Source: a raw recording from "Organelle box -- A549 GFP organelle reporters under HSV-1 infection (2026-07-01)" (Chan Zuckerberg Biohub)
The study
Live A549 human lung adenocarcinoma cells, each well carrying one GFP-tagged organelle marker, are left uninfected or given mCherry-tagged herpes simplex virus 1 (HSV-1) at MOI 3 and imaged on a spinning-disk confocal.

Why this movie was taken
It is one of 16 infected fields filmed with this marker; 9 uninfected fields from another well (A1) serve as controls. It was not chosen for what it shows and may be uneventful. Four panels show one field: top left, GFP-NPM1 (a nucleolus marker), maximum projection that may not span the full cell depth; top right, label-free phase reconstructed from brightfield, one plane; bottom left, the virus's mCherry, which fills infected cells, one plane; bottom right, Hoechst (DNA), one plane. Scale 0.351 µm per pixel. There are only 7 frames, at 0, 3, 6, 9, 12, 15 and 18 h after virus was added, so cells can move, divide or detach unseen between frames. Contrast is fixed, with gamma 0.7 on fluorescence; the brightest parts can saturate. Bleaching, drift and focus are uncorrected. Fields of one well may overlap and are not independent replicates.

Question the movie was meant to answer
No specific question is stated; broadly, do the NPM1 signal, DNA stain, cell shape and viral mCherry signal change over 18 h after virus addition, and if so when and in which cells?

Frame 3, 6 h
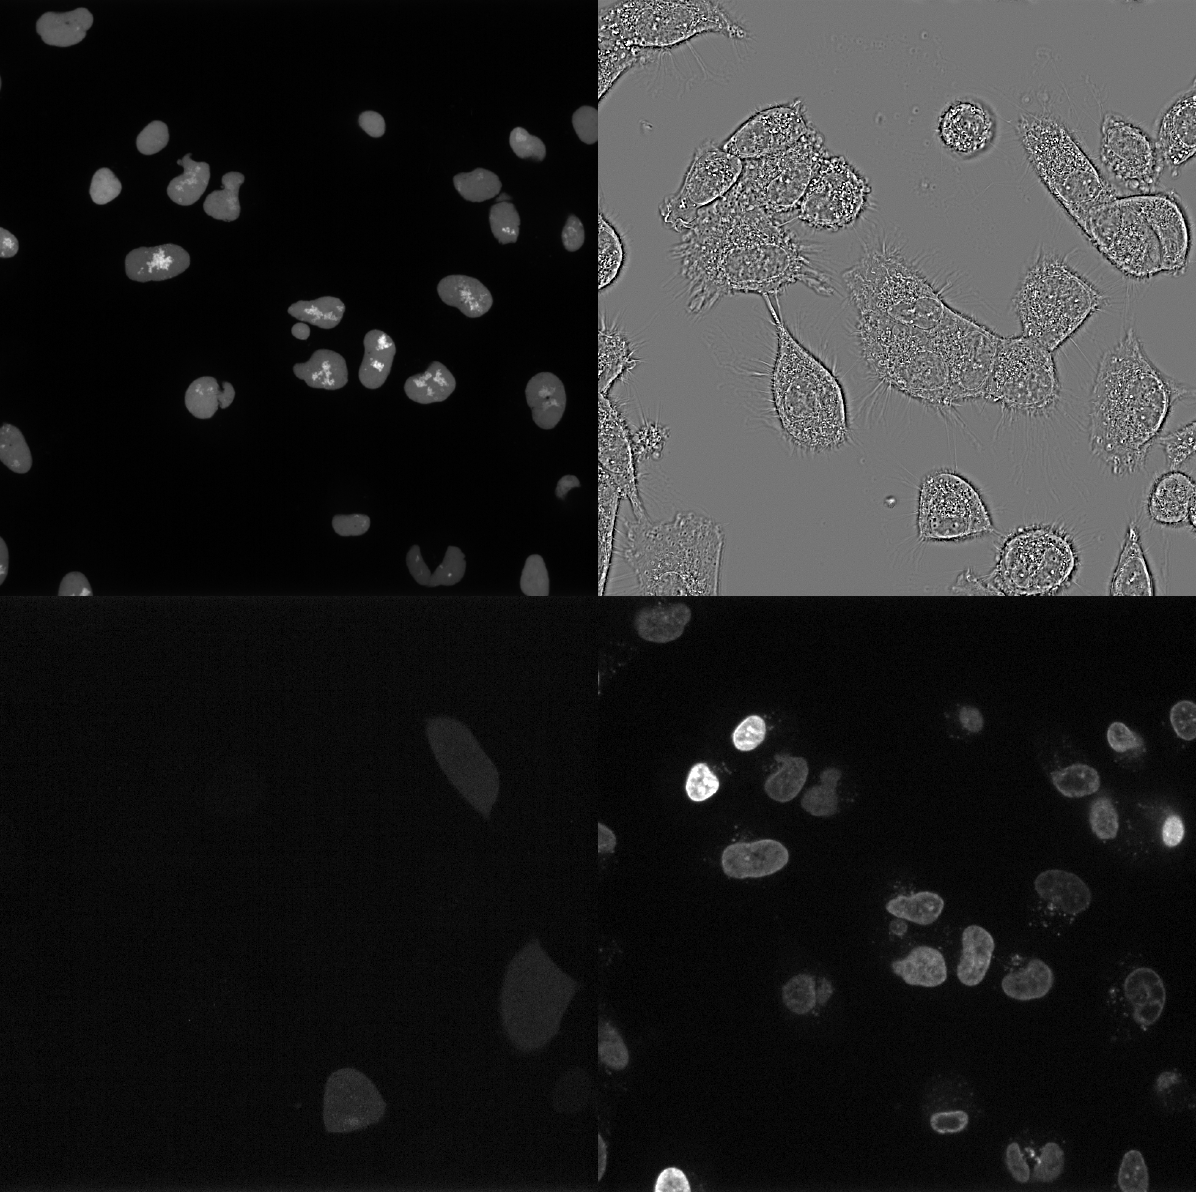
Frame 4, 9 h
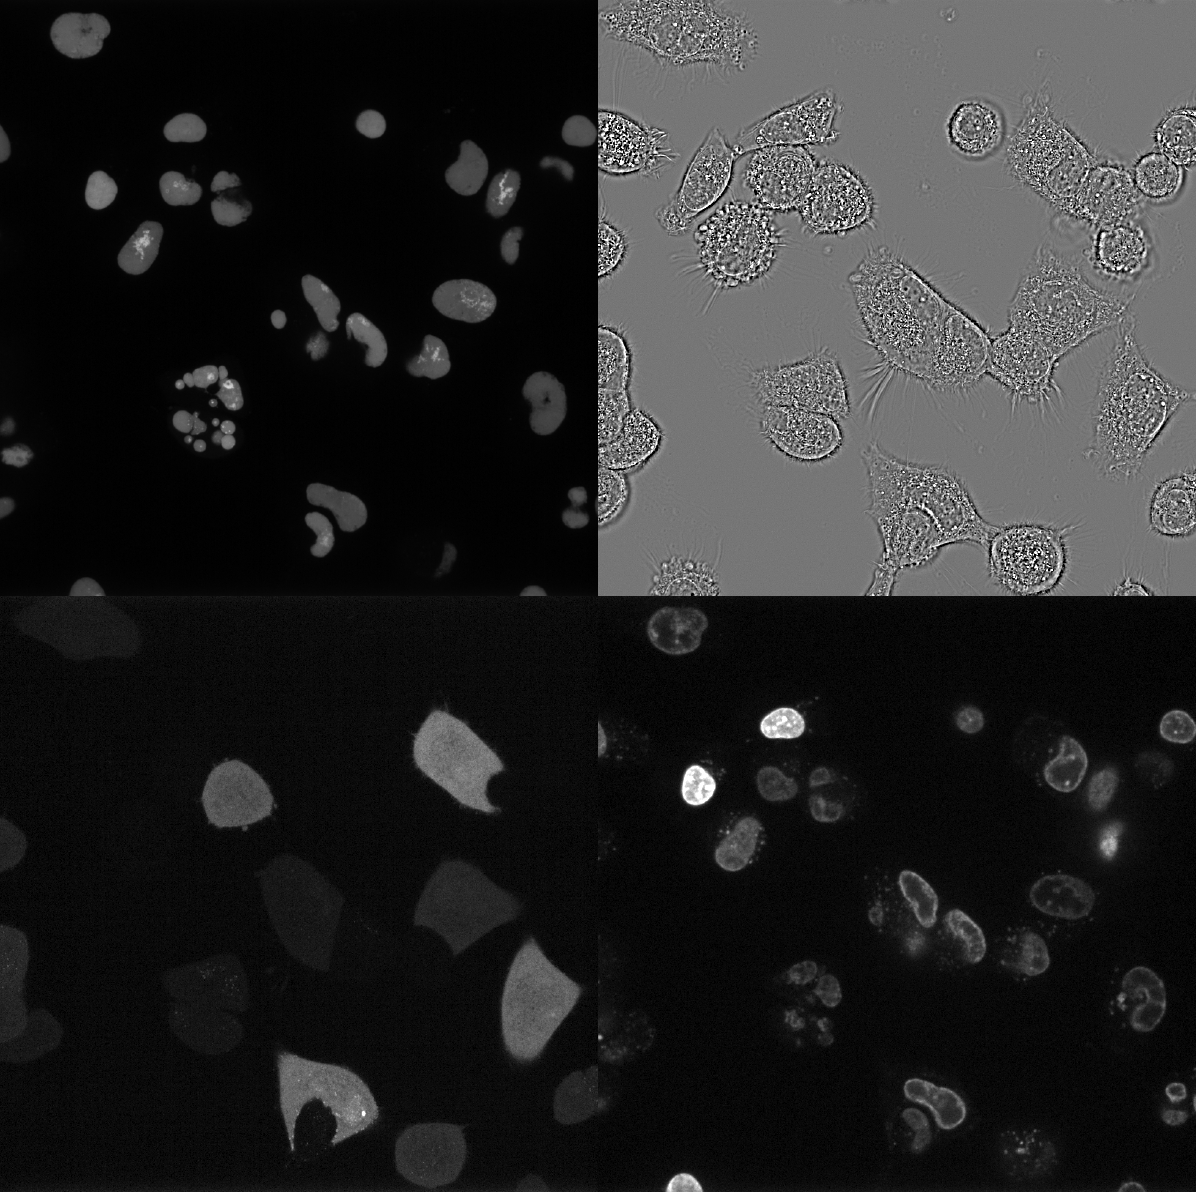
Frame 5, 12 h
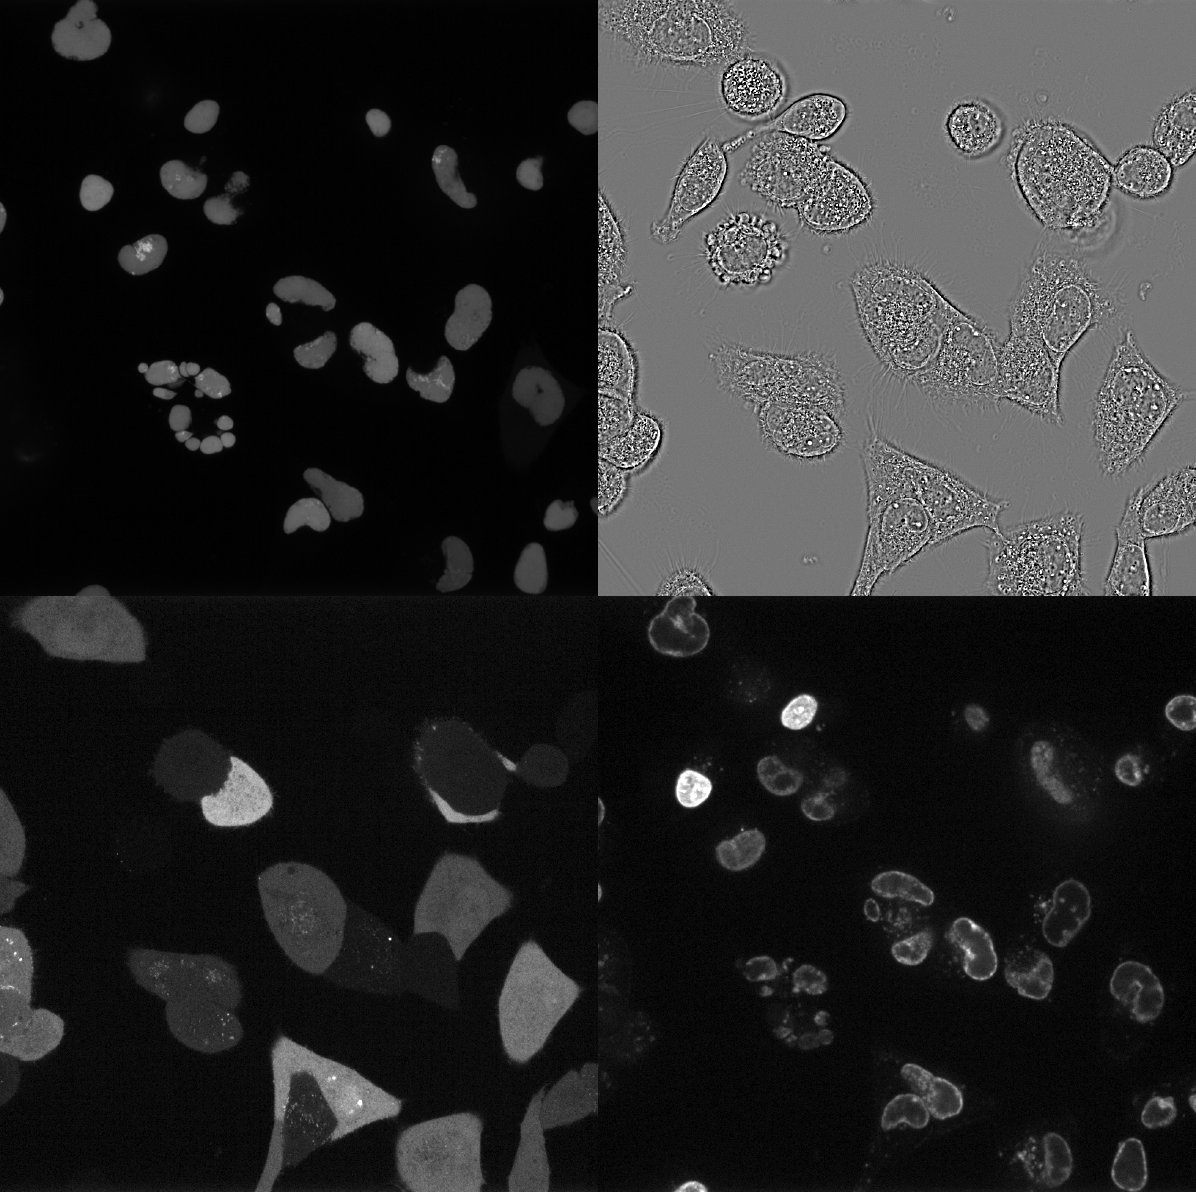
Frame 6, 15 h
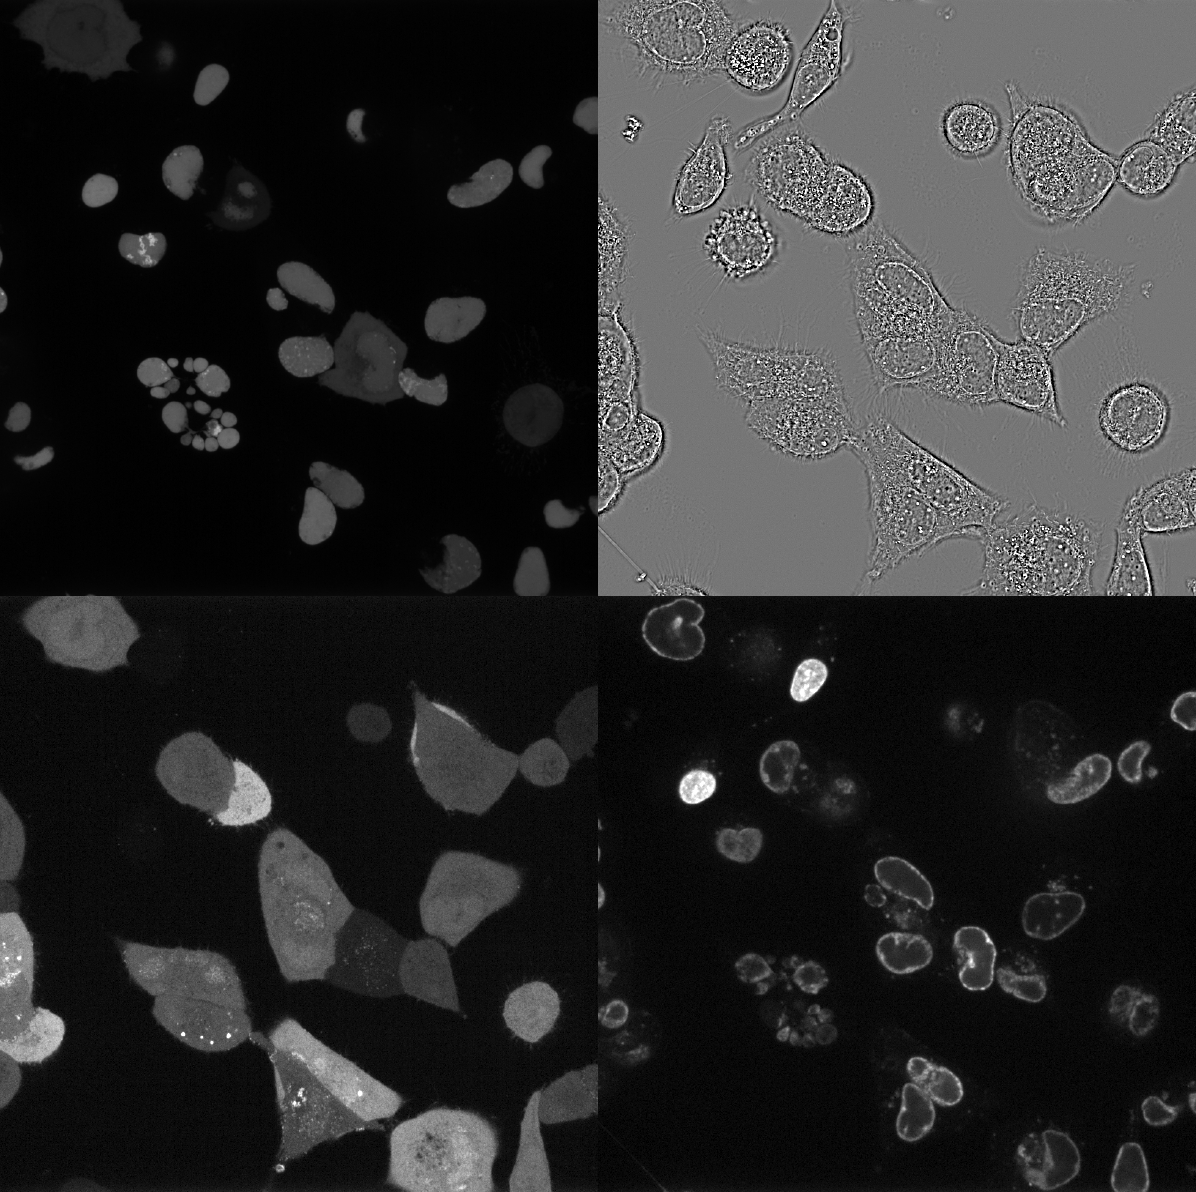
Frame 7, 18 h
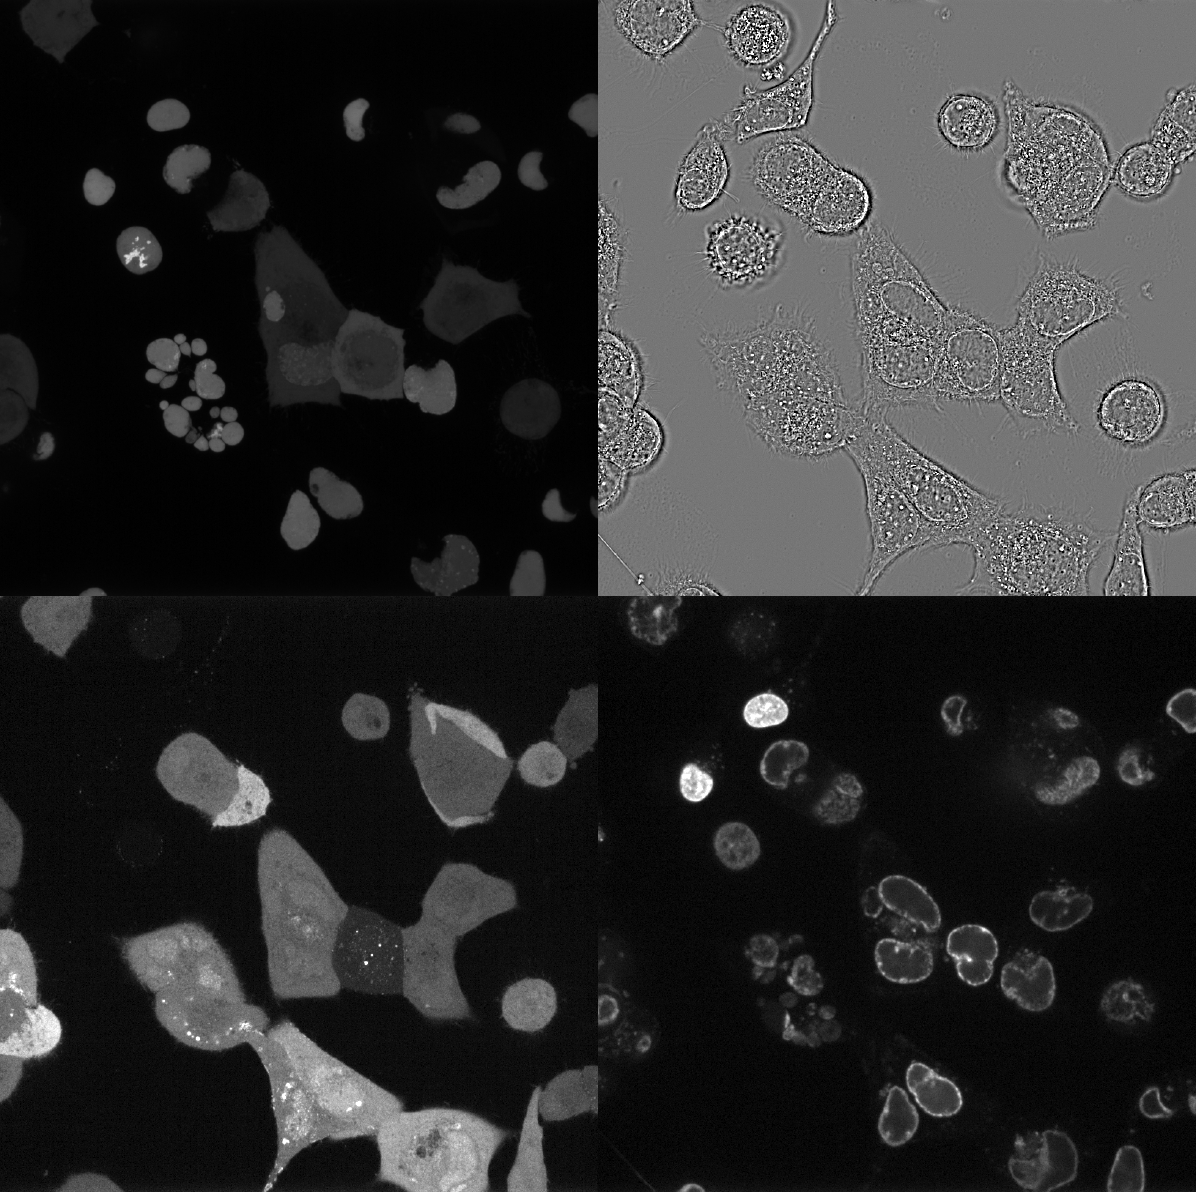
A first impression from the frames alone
Leaky nuclei become dimmer for NPM1 than their own cytoplasm, and nuclei sharing one cytoplasm differ. Seen: some nuclei appear as dark areas inside a GFP-filled cytoplasm. In the large central cell the upper nucleus is dimmer than the cytoplasm, the lower brighter, and the micronucleus brightest. Inference: passive leakage should only equalise the pools, so cytoplasmic retention (for example on RNA), active export, exclusion from replication compartments or nucleus-specific envelope change is needed. Differences within one cytoplasm argue against a purely cell-wide transport change. Cell thickness could contribute, because GFP is a maximum projection.

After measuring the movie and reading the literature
Some infected nuclei become dimmer than their cytoplasm
Late in herpes infection, 9 of 16 measurable cells that had released the nucleolar protein NPM1 had a nucleus dimmer than the cytoplasm in at least one frame, and in one cell three nuclei had lost different amounts.

What could not be tested comes first: no z-stack, no matched inert reporter and no block of export were available, so the mechanism is open. What is seen is a distribution.

NPM1 normally sits in nucleoli. In these infected cells it spreads through the nucleus and, mostly at 15-18 h, some cells show it throughout the cytoplasm. In the large central cell, three bright nuclei at 15 h had diverged by 18 h: 42, 97 and 177 against a cytoplasm near 57. That is one cell, and it is the only such case found.

Nuclei dimmer than their cytoplasm are commoner. Of 16 leaky infected cells that could be measured in four fields of one well, nine read 0.85 or lower in some frame, down to 0.58. They occur in all four infected fields, though one field gives a single cell near its edge. Six of 16 did not invert, and one more was set aside because mCherry was inverted with it. In two uninfected movies, none of 13 cell-timepoints with diffuse GFP fell below 0.9.

Several results go against a simple story. Uninfected interphase-like nuclei leak too: one lobed nucleus leaked at 15 h and had refilled by 18 h, but reached only 1.15. Three infected cells inverted at 15 h were near or above equality at 18 h, two of these by a weaker measurement. The dark state may be transient, or hidden in the projection as cells contract. In one of the nine inverted cells mCherry was also slightly low (0.89).

Could the projection have made this? A simulated uniform protein gave 1.00-1.03, so shape alone is unlikely. The same model says a full-depth projection should hide much of a deficit, which means the measured values need a partial stack or little cytoplasm above the nucleus. The raw 3D stacks in the archive could decide.

The first reader said differences within one cytoplasm argue against a purely cell-wide transport change. That is fair, but staging may suffice: two of two cells caught midway at 15 h and measurable later were inverted at 18 h. The claim that passive leakage must equalise is too strict for an oligomeric RNA-binding protein (established knowledge). Binding, exclusion and export remain unseparated.

The record reports none of this. The nearest paper opened shows late HSV-1 pore and envelope damage by electron microscopy; another shows B23 redistribution by UL24. The paper on HSV-1 envelope breakdown could not be read. What remains new is the fall below the cytoplasmic level and, from one cell, unequal release among its nuclei.

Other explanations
1. Projection and cell shape alone (about 10%). A simulated uniform fluorophore gave 1.00-1.03, never below 1. Against my use of it: with a full-depth stack even a true 0.4 gave 0.87-0.90, so the measured 0.58-0.78 needs a partial stack or little cytoplasm over the nucleus; the model is simple. Loss of inversion as cells contract could also be projection hiding it.
2. Active export or lost import without loss of the barrier (about 20%). NPM1 shuttles and the Hoechst rim looks closed; unequal nuclei in one cytoplasm speak against a purely cell-wide change, but not against per-nucleus export. Untested.
3. Exclusion by replication compartments or crowding (about 30%, overlaps the best explanation). Against as sole cause: marginalised nuclei are filled brightly just before release.
4. Spontaneous nuclear rupture as in uninfected cells (about 15% as the whole story). For: seen once in A_1_2. Against: that nucleus did not invert and refilled; infected ones did not refill in the frames available.
5. Mitosis (under 3%): mitotic controls read 0.91-1.73 with condensed DNA.
6. Central cell is really two cells (about 7%): mCherry and phase look continuous.
7. Dying cells (about 15% as contributor): several leaky cells later round or shrink.

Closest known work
Nearest opened: PMC6584977 (passages). Same: late HSV-1 damage to nuclear pores and envelope, a route for leakage. Differs: electron microscopy in Vero cells; no live nuclear protein reporter or nucleus/cytoplasm ratio in the passages read.
PMC3019417 (opened, a check, short abstract): HSV-1 UL24 redistributes B23/NPM1. Same protein and virus; no inversion or per-nucleus timing.
PMC4962089 (passages): live reporters of nuclear rupture in lamin-deficient cells; not viral.
PMC5838202 (passages): NPM1 oligomers in HeLa.
PMC12204162 (passages): HSV-1 nuclear aggregates; no NPM1 match.
PMC4704560 (abstract only): NPM1 binds HSV-1 US11.
PMC4101023 (Maric 2014, HSV-1 nuclear envelope breakdown): not available, the most likely overlap, unread.
Left as new, not found in ten searches: live NPM1 falling below the cytoplasmic level, and unequal release among nuclei of one cell.

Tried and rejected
The returned report counted six inverted cells and called B_1_11 negative and all diffuse controls mitotic, rounded or newly divided. Checks corrected all three: nine of 16 cells, one case in B_1_11, and leaky interphase-like nuclei in controls. A check's ring mixed in background and neighbours and was dropped; a check's loose ring was replaced by an interior ring. The left-edge cell was excluded because mCherry inverted with it. Manual disks falling outside cells were discarded (C2 in main frame 7; some). Active export was not testable. No second multinucleate cell with unequal release was found. Two further searches were refused.

